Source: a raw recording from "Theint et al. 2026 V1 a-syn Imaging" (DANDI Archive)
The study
Lewy body dementias involve alpha-synuclein aggregates in cortical neurons and impaired visual perception. Thy1-jRGECO1a mice had primary visual cortex (V1) injected with alpha-synuclein pre-formed fibrils, which seed aggregates, or a control solution, and were imaged awake through a cranial window over the following months.

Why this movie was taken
It is one of many recordings of spontaneous or grating-evoked activity, not picked for its content, and may be uneventful. This one is 1 month after injection, head-fixed before a black screen, in upper layers of V1; which injection the mouse got is not stated. jRGECO1a brightens in neurons and their processes when they fire; it does not report aggregates. Left: fluorescence, fixed contrast. Right: dF/F in the same field against each pixel's 30th percentile, 0% (black) to +72% (white); faint flickering grain is photon noise. Excerpt of 600 of 3000 raw frames at 10 Hz, 4 averaged per frame (0.4 s), 0 to 59.6 s; brief events are blurred. Pixels 1.1 µm. Frames were rigidly aligned, but motion in depth remains and bleaching is uncorrected. View may be rotated or mirrored.

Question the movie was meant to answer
Which neurons, if any, are spontaneously active without visual stimulation, how often, and are their events shared or independent?

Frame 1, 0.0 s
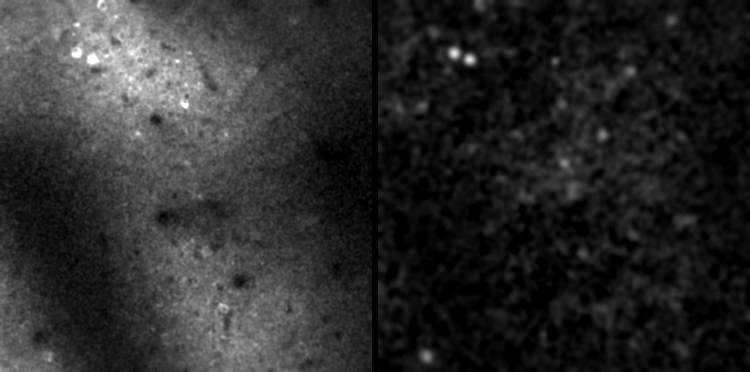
Pyramidal neurons in the upper layers of V1 sit in a dense felt of dendrites and axons, and in this Thy1 line many of them carry jRGECO1a, which brightens when spikes let calcium into the cell. The diffuse glow is mostly this neuropil. Small dark gaps within it are probably capillaries or unlabelled cell bodies, and the broad dark bands are probably shadows of surface vessels, where activity will be harder to detect.

Awake cortex fires without visual drive, through recurrent excitation shaped by inhibition and by arousal and movement signals. In other work on upper-layer V1, this firing is typically sparse. The recording asks which cells fire before a black screen, and whether they fire alone or together. Alpha-synuclein seeding could alter that balance, but the injection is not stated and aggregates are not reported.

At this moment the network is mostly quiet. Two neighbouring soma-sized cells are strongly above their own baselines, and a third, far across the field, is moderately raised. A few fainter spots may be weakly active cells or processes, and the slight central haze may be neuropil activity. The pair could share input or coincide by chance; one frame cannot show when either began, and brightness in raw fluorescence alone does not prove firing.

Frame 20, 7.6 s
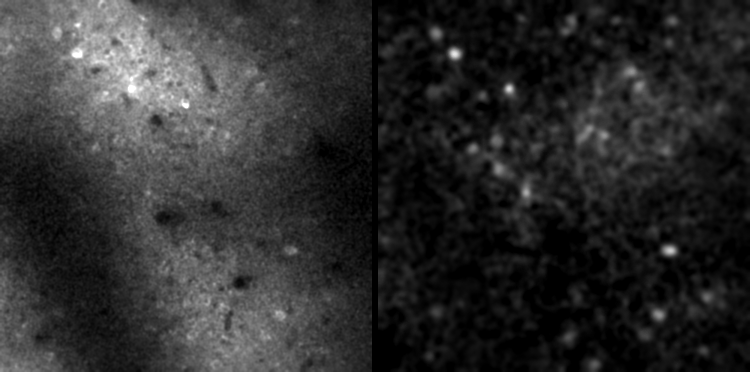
Individual neurons take turns firing, so activity passes through a changing set of scattered cells. The original pair has faded by 1.2 s, while a close neighbour is strongly active. One member of the pair then returns without its partner at 1.6 to 2.0 s and again at 7.6 s, which weakens the idea that they are tightly coupled.

The widest moment is 1.6 to 2.0 s, when about ten cells, mostly in the upper field, stand above baseline together. Fine tissue texture holds steady then, so refocusing is unlikely to have gathered them. Brief shared drive is plausible, but a group of this size could also arise by chance overlap.

Two other neurons, about 60 µm apart, rise together twice, at 2.0 to 2.4 s and more strongly at 4.0 to 4.8 s, perhaps through common input. They then separate: one outlasts the other at 5.2 s, and the other refires alone from 5.6 to 6.4 s. In Thy1-jRGECO1a mice the V1 signal halves in about 0.11 to 0.18 s after a response (PMC6181368, lightly anesthetized), so signals held this long imply repeated spikes.

The diffuse neuropil signal sinks across the field from 4.4 to 5.2 s, then returns, with a patch brighter at 7.6 s. That could be a shared lull in synaptic and dendritic activity, but motion in depth could also dim it.

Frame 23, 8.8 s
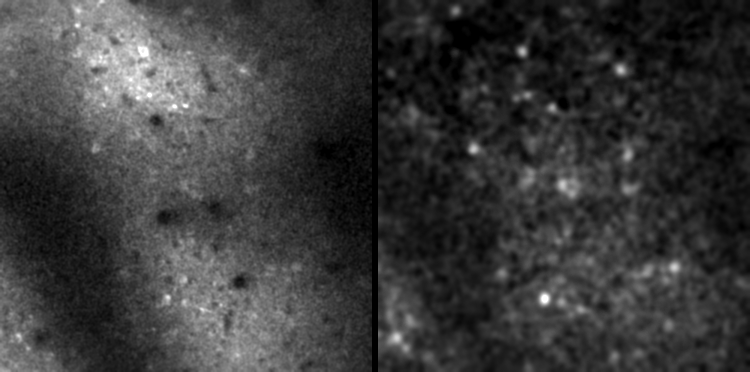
The network passes through a brief lull, then a broader rise in activity. By 8.0 s several neurons have dimmed and the neuropil has slipped back, a shallower dip than at 5.2 s. The neuropil is widely raised by 8.4 s and further by 8.8 s, when scattered spots and short process segments also brighten. A shared surge of synaptic input, perhaps linked to arousal or movement, could drive this.

Individual cells still keep their own timing. One neuron stays active from 8.0 to 8.8 s, through the lull and recovery, while another fades by 8.4 s. A third is bright at 8.0 and 8.4 s, but by 8.8 s the signal lies about a soma's width away, so a neighbour has probably replaced it. A soma-sized patch appears at 8.4 s with patchy signal still near it at 8.8 s, and the strongest spot emerges only at 8.8 s.

Thin processes and puncta come into view at 8.8 s just as a bright soma drops out, and fine tissue texture had already changed abruptly between 8.0 and 8.4 s. A shift in depth, perhaps from animal movement, therefore probably explains part of this apparent recruitment, so it is not yet secure evidence of synchronous firing.

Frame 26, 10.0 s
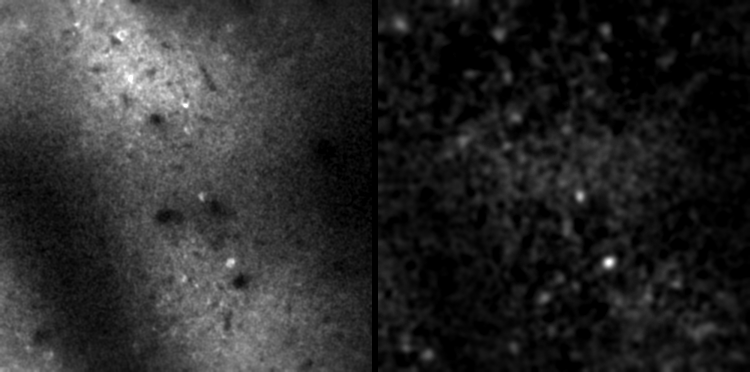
The neuropil surge peaks and then collapses, leaving sparse, cell-specific activity. The neuropil climbs further at 9.2 s, when the whole field is about 14% above average, falls at 9.6 s and is back near average by 10.0 s. In other V1 imaging, neuropil fluctuations not tied to a stimulus are coherent over long distances (PMC5519560), so shared synaptic drive could produce such a surge. Its last part, however, forms a central band running straight across the whole field, through the vessel shadows, a shape that brief movement during scanning could also produce.

Against this falling background, one neuron beside a small dark gap brightens strongly between 9.2 and 9.6 s and stays bright at 10.0 s, which fits a burst of spikes. A second, smaller spot nearby becomes clear only at 10.0 s, so the two are not tightly synchronous. Another spot, far from them, peaks at 9.6 s and has faded by 10.0 s.

Nearly all the puncta and process segments seen at 8.8 s, including the strongest spot, are lost by 9.2 s. This sensor can dim that fast once firing stops, and tissue texture does not jump in that step, so either the end of a brief burst or drift in depth could explain it.

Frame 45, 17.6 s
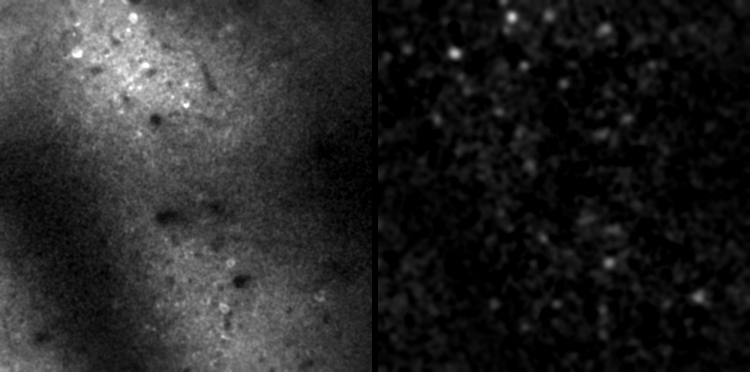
The network falls into its deepest silence so far, then resumes firing with a different set of neurons. The neuropil drops by 10.4 s and stays low for over 3 s. At 11.2 s the neuron beside the dark gap is still bright and a distant cell is active, but by 12.4 s hardly any cell stands above baseline. At 12.8 and 13.2 s none does, and the whole field is about 14% dimmer than average. Tissue texture holds steady across the lull, so refocusing is unlikely. Shared excitation probably withdrew after the surge near 9 s. Even vessel shadows and small dark gaps dim in proportion at the deepest point, so a change in illumination or light collection may add to it.

The neuropil recovers by 14.8 s, and the small spot from 10.0 s returns weakly. By 16.4 s the neuropil has dropped again, yet three scattered neurons are strongly active. One of these stays bright at 17.6 s, one is lost, and one dims while its close neighbour brightens. Neuropil level therefore does not closely predict individual firing.

The neuron beside the gap is moderately raised again at 17.6 s, so it is a repeat participant. Ring-shaped somata, probably with sensor excluded from the nucleus, are clearer then, so slight depth movement may contribute to the brightening.

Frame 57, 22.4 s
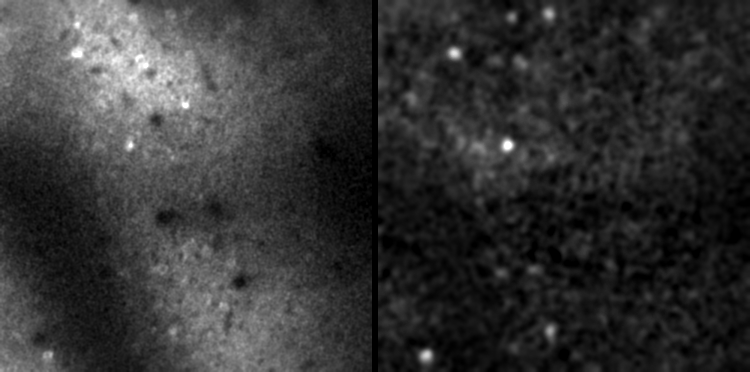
One neuron keeps firing, while others join it only briefly. This cell, already bright at 17.6 s, stays raised without a break through 22.4 s, and because the sensor signal decays within a few tenths of a second it must be spiking repeatedly. Its touching neighbour is bright with it at 18.4 and 19.2 s, then drops out by 20.0 s, so even this close pair shares activity only transiently.

Elsewhere, a neuron far across the field flashes at 18.4 s and has nearly faded by 19.2 s, and another flashes near 20.4 s and is gone by 21.2 s. Two widely separated cells are bright at 20.0 s, but one is lost by 20.8 s while the other declines into 21.6 s. Another climbs between 20.0 and 22.4 s in uneven steps, dipping by about half at 20.8 and 22.0 s before its highest level, as separate bouts of spikes would produce.

At 22.4 s a compact spot brightens sharply where a weak spot with a thin, probably dendritic, extension appeared at 20.0 s. Surrounding neuropil rises too, suggesting local shared input, but many ring-shaped somata look less distinct, so depth movement may contribute.

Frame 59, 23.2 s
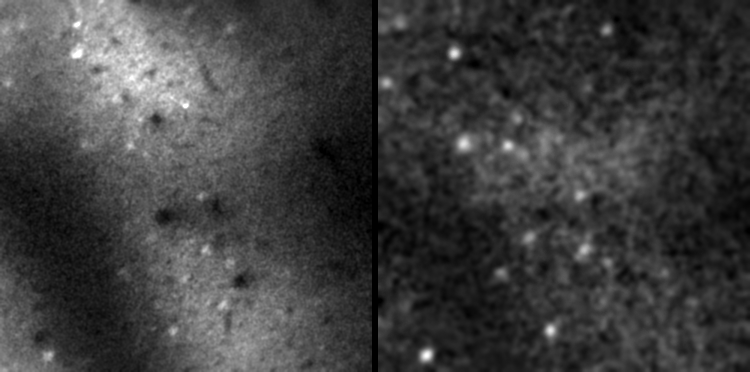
Several neurons join a neuropil rise already under way, while cells that were active keep their own time courses. The whole field, near average at 22.0 s, is about 8% above it by 22.8 s and about 13% at 23.2 s, most clearly in a broad central band, as a loose group of soma-sized spots appears below it and a few others appear far away. Shared recurrent input could raise both. One of the group was already faintly raised at 22.8 s, so its onset came before this last step of the rise.

Two widely separated neurons stay strongly active throughout, and a third strengthens gradually, probably through repeated spiking. The compact spot that flared at 22.4 s holds at 22.8 s and weakens by 23.2 s, just as another spot close by brightens.

Some bright ring-shaped somata drop from view at 23.2 s, and the fine texture now resembles that of the surge near 9 s. The band again crosses the vessel shadows. The brain may therefore have moved to a similar depth both times, so the apparent co-activation is suggestive, not secure.

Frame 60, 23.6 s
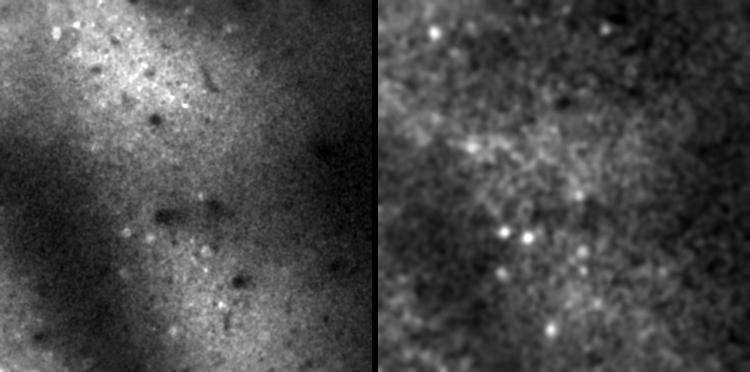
The neuropil rise reaches its highest level so far, nearly 19% above average, and the visible set of active neurons turns over. Two widely separated somata that were strong at 23.2 s fall to near their resting level by 23.6 s, while a soma not evident before appears near one of them. Firing that stopped could do this, since in Thy1-jRGECO1a cortex the signal halves in about 0.11 to 0.18 s (PMC6181368). Both cells stopping within the same 0.4 s could reflect a shared loss of drive, chance or a depth shift. Fine puncta also change, but the overall tissue texture changes only slightly more than usual, so displacement is possible rather than established.

Within the loose group, one soma already faintly raised at 23.2 s brightens strongly, and a close neighbour appears beside it at similar strength. Shared local input could drive both, although the neighbour could also be a cell entering focus. The other members hold or dim slightly, so even here the rise is not uniform. Arousal or movement could both raise neuropil activity and displace the brain, which would make the two hard to separate.

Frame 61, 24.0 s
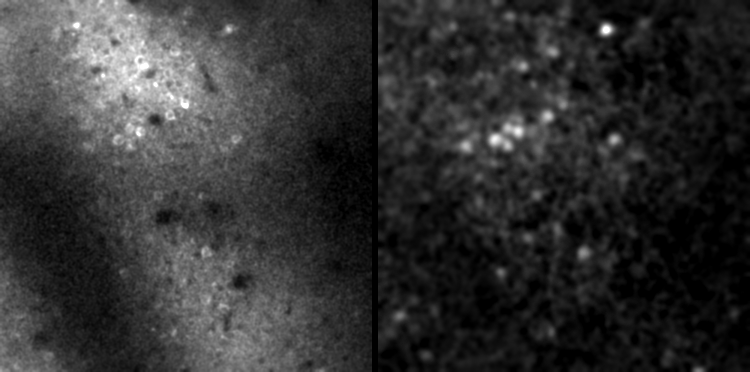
A cluster of neighbouring neurons becomes active together as the neuropil surge collapses. By 24.0 s several ring-shaped somata close to one another, along with a few scattered cells, stand above baseline, most of them after being near rest at 23.6 s. Tissue texture changes no more than usual in this step, so joint firing late in the surge is a likely reading. Many rings elsewhere look sharper, however, so better focus may add to it.

The two strong neighbours in the loose group dim together by 24.0 s but keep roughly a quarter to a half of their extra brightness, as expected when calcium clears after firing stops. Their joint rise and fall mildly supports shared local input. The neuropil falls steeply across the field within 0.4 s. Fading synaptic drive could explain that with so fast a sensor, though depth movement may contribute.

One rounded soma in the loose group stays raised throughout, which is the best evidence of continuing activity. A distant soma, already faint at 23.6 s, becomes the strongest signal, probably through firing.

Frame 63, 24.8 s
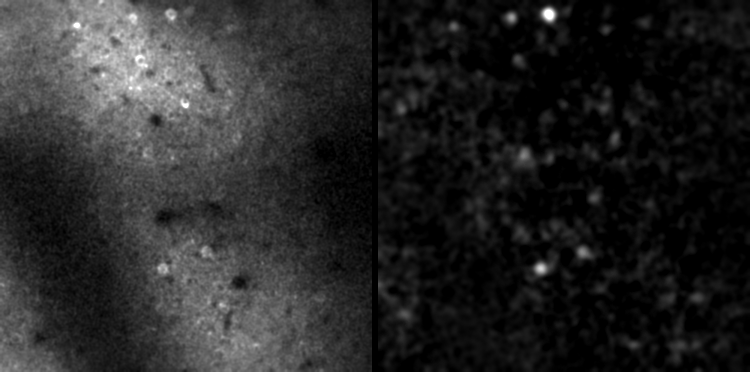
The cluster of ring-shaped somata loses its signal over 0.8 s, and the network settles back to average neuropil with only a few strong cells. Some of the cluster is near rest by 24.4 s, while other members stay bright then and fade by 24.8 s, so they did not all stop at once. Tissue texture is steadier than usual over this time, so the rings probably fade as calcium clears rather than by leaving focus. That strengthens the case that the cluster fired together after the surge, though one event cannot show that its cells share input.

The rounded soma in the loose group brightens at 24.4 s as the neuropil falls, then dims by 24.8 s. Its nearby neighbour, faint at 24.4 s, becomes the brighter of the two, so they are staggered rather than locked together. Another soma, to one side of the cluster, peaks at 24.4 s and has mostly faded by 24.8 s.

The strongest cell, near one edge of the field, appears at 24.4 s and persists. With the plane steady, sustained firing is the likeliest cause.

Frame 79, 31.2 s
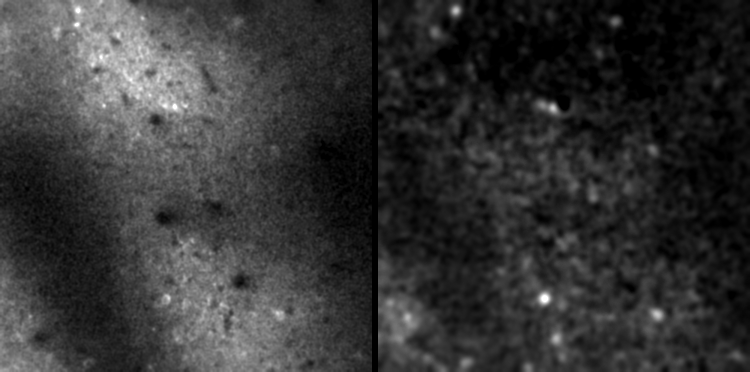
The network sinks into another quiet spell, then a neuropil rise returns together with signs of a depth shift. In the loose group the two neighbours hand over: the rounded soma's neighbour stays bright through 26.0 s, and the rounded soma takes over at 26.4 and 26.8 s as the other fades. With tissue texture steady, this favours separate spike trains. The neuron that fired through 23.2 s is active again from 25.6 to 26.8 s, with a short, probably dendritic, extension.

By 28.0 s the neuropil is low and one edge cell dominates. It stays strong through most of the time to 30.8 s and is faint by 31.2 s, so repeated firing can continue while shared drive is weak. It is one of the two cells that rose together near 4.0 s, but its partner is silent here, so they are not tightly coupled.

At 31.2 s the neuropil brightens in the central and lower field. A persistently bright ring-shaped soma has vanished, falling below its own baseline beside newly visible puncta, and the strongest soma lies where the strongest spot was at 8.8 s. Fine texture also resembles that moment. The brain has probably returned to the same depth, which contributes to the rise and may have brought that soma back into view.

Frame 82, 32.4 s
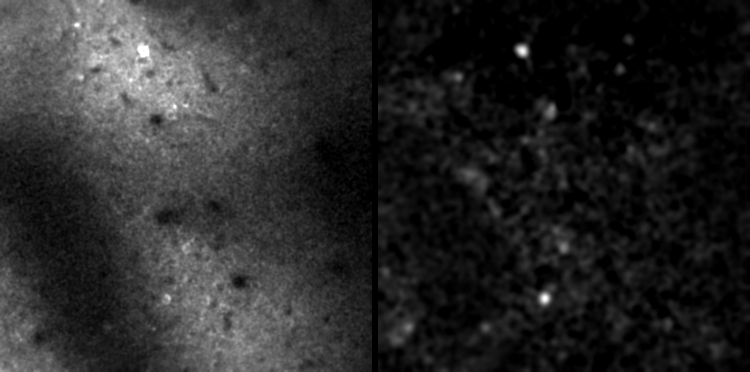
The neuropil rise at 31.2 s subsides within about 0.4 s, and the network returns to sparse firing led by a few cells. Tissue texture is now unusually steady, so most of these changes are probably real activity. The strongest soma in the loose group dims at 31.6 s but is bright again at 32.0 and 32.4 s, so it has probably refired. A companion to one side fades stepwise over the 1.2 s, as waning firing would produce.

In the centre, a weakly raised cell flashes at 31.6 s, with a short, probably dendritic, extension, then is weak by 32.0 s and lost by 32.4 s. It peaks as the loose-group soma dips, so the two do not share one time course.

Far from both, a soma visible only as a dim resting ring at 32.0 s becomes intensely bright by 32.4 s while the neuropil stays low. Because the ring was already in focus, this is a strong burst, probably driven by cell-specific input, rather than a cell entering the plane.

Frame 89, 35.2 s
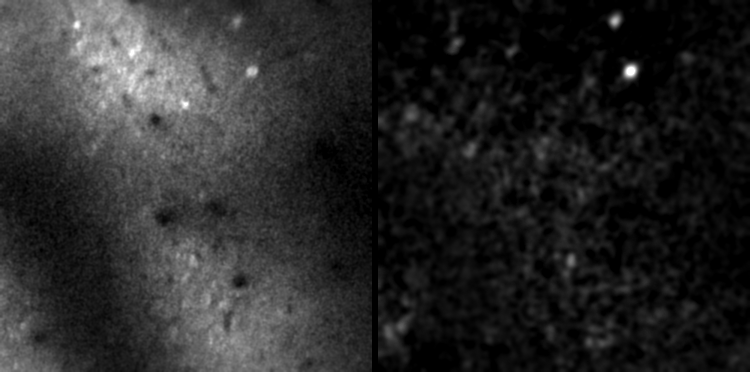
Firing passes from one pair of neurons to another, although a depth shift near 34 s probably sharpens the switch. The intense soma from 32.4 s holds through 32.8 s, drops sharply by 33.2 s and is lost by 33.6 s; tissue texture is steady over this time, so its firing has probably stopped. The loose-group soma outlasts it, staying strong to 33.2 s and fading by 33.6 s as a close neighbour joins it. Such staggered offsets fit separate spike trains more than one shared event. Both loose-group cells are gone by 34.4 s, after a brief neuropil rise at 34.0 s and a change in nearby puncta and ring-shaped somata, so depth movement probably sped their loss.

Elsewhere, a soma brightens at 33.2 s, a touching neighbour joins at 33.6 s, and that neighbour dominates by 34.4 s, ring-shaped with a dark, probably nuclear, centre. It stays strong through 35.2 s alongside another soma near the field edge. These are the two cells, about 60 µm apart, that rose together near 2.0 and 4.0 s. Neuropil is low at 34.4 and 34.8 s, so their sustained signal probably reflects repeated, cell-specific firing. The recurring pairing makes common input more plausible, but the edge cell also fired without its partner near 28 to 30 s, and joint refocusing remains possible.

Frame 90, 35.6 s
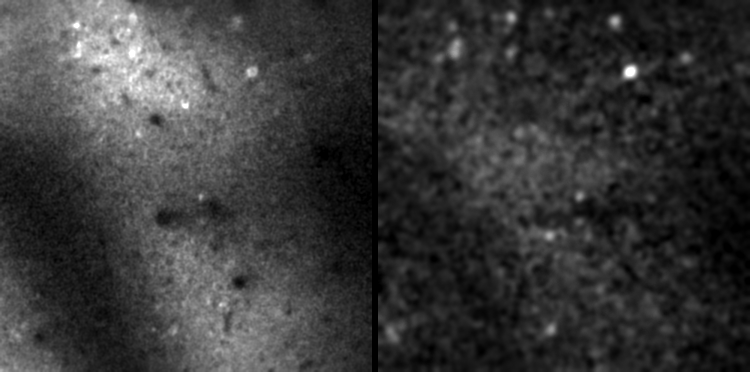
The neuropil brightens across most of the field within 0.4 s, most clearly in a central band, ending the low stretch. Shared synaptic drive may be returning, but the imaged plane has probably moved too: ring-shaped somata sharpen, new puncta appear in raw fluorescence, and two faint spots, one in the central field and one lower down, drop out. Neuropil rises have repeatedly come with such shifts, which would fit arousal or body movement both exciting cortex and displacing it, though movement alone could mimic the rise.

The strong ring-shaped soma stays bright through the change, with its dark, probably nuclear, centre now clearer, so it is the most secure active cell. Its companion near the field edge dims modestly, through calcium clearance or defocus. Far to one side, a faintly raised elongated signal strengthens and another soma-sized spot appears near the edge. Firing or refocusing could explain both, so this does not yet show shared recruitment.

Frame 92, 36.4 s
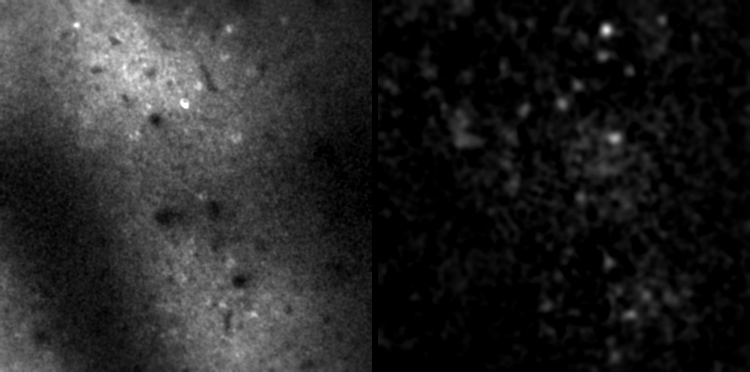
The neuropil rise breaks up into patches and then collapses by 36.4 s, so it lasted only about a second. Waning synaptic drive could contribute, but the steep final fall and the exchange of somata again point to depth movement. At 36.0 s a branched, probably dendritic, segment and hazy patches beside it stand out in the central field, and most of this is lost 0.4 s later, so processes may simply have passed through focus.

Two cells that were bright together at 9.6 s, the neuron beside the small dark gap and a cell near the far edge, are bright together again at 36.0 s. Fine tissue texture also resembles that at 9.6 s. The brain has probably returned to a similar depth, which weakens their pairing as evidence of shared input. The edge cell lies about a soma's width from the companion of the ring-shaped soma, so it is probably a neighbour that has replaced it in view.

The strong ring-shaped soma dims sharply by 36.0 s, though its ring is still faintly visible, and is nearly gone by 36.4 s. Calcium clearance after firing stopped may have begun the fall, with defocus probably hastening it.

A new soma brightens at 36.4 s against falling neuropil, which fits cell-specific firing. Several weaker spots appear with it, so refocusing is equally plausible and shared recruitment remains unproven.

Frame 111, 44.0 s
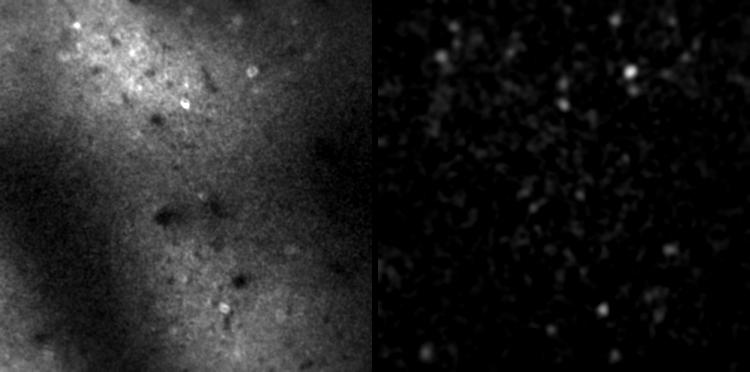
Firing moves through scattered neurons while the shared neuropil signal hovers, sinks from 38.4 to 40.0 s and partly returns. Two cells about 30 µm apart flash together at 37.2 s and have largely faded by 37.6 s, when another soma is intense. That soma is gone by 38.8 s, when a distant cell dominates. The distant cell is weak by 40.0 s, at the neuropil low, and bright again from 40.4 to 41.6 s, so it probably refired.

From 40.8 to 41.6 s two or three close neighbours are bright with it, the clearest local co-activation in this stretch. They have largely faded by 42.0 s, before tissue texture changes abruptly between 42.0 and 42.4 s, so their firing probably ended together and shared input is plausible. By 42.8 s a slightly displaced soma stands out instead, and there a depth shift may contribute.

A ring-shaped soma, absent at 40.0 s, is active at 41.6 s, dims by 42.8 s and is strong again at 43.2 and 44.0 s. With its position unchanged and neuropil low, repeated cell-specific firing is likely, though its sharper ring at 44.0 s suggests better focus too. Another soma, brightest at 40.4 s, is lost by 42.8 s. Mostly staggered, independent activity therefore still fits best.

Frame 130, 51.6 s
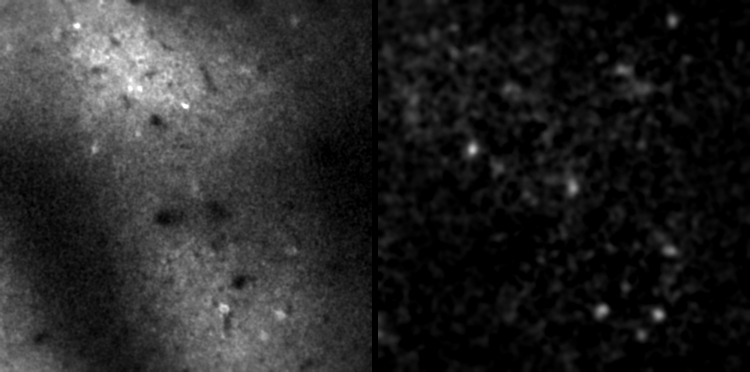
The network shifts from a few sustained cells to a diffuse neuropil rise, then to new and returning cells. The ring-shaped soma from 44.0 s stays active to 47.6 s and a lower-edge soma, strong by 45.2 s, holds to 47.2 s, probably through repeated spikes in each. Both dip at 46.0 s and recover, which may be chance or slight movement. At 48.0 s both are gone, almost no soma stands out, and a streaky haze, perhaps processes entering focus, fills the centre. Fine tissue texture changes more across these moments than at any earlier time, so a depth shift probably removed them.

Three separated somata are intense at 49.2 s. One lies about two soma widths from the old ring, so it is probably a neighbour; it fades by 50.4 s, when the others have also dropped. All three were also bright together at 1.6 to 2.0 s, two of them about 140 µm apart. That recurrence makes a shared burst more plausible, though refocusing could still have revealed them.

Two distant cells active at 45.2 s are bright together again at 51.6 s as neuropil recovers. Their repeated pairing hints at common input, chance or a return to the same plane.

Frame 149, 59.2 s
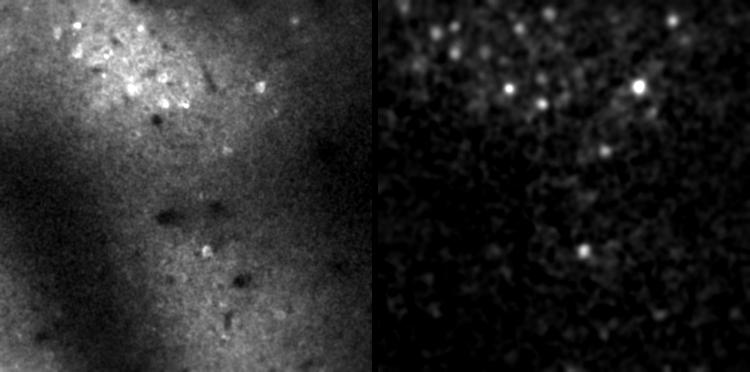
The network swings from sparse firing to a deep lull at 58.0 s, then to a broad group of bright somata in the upper field by 59.2 s. One neuron stays strong from 52.8 to 55.2 s, probably through repeated spikes, and is gone by 56.0 s, just as tissue texture changes abruptly, so refocusing probably removed it. The strongest cell at 59.2 s lies slightly beyond it and is the neighbour that was intense at 49.2 s. A lower-field soma, active at 51.6 s, fades by 53.2 s and returns by 54.4 s, which fits independent refiring. Two other widely spaced cells brighten together at 54.4 to 54.8 s.

At 59.2 s, two close neighbours that were weak together at 54.0 s are strong together, and a distant cell from 51.6 s returns. The three somata that were intense at 49.2 s are all active again. Tissue texture changes between 58.0 and 58.4 s, resembling that at 49.2 s, then holds while these cells brighten at 58.8 and 59.2 s. A return to an earlier plane may have brought them into view, but it probably did not cause their rise, so shared input is plausible. Neuropil also rises mainly around this upper group.

Overall, scattered, mostly staggered firing remains better supported than network-wide synchrony, although a few cells do seem to recur together. Depth movement makes event rates unreliable.

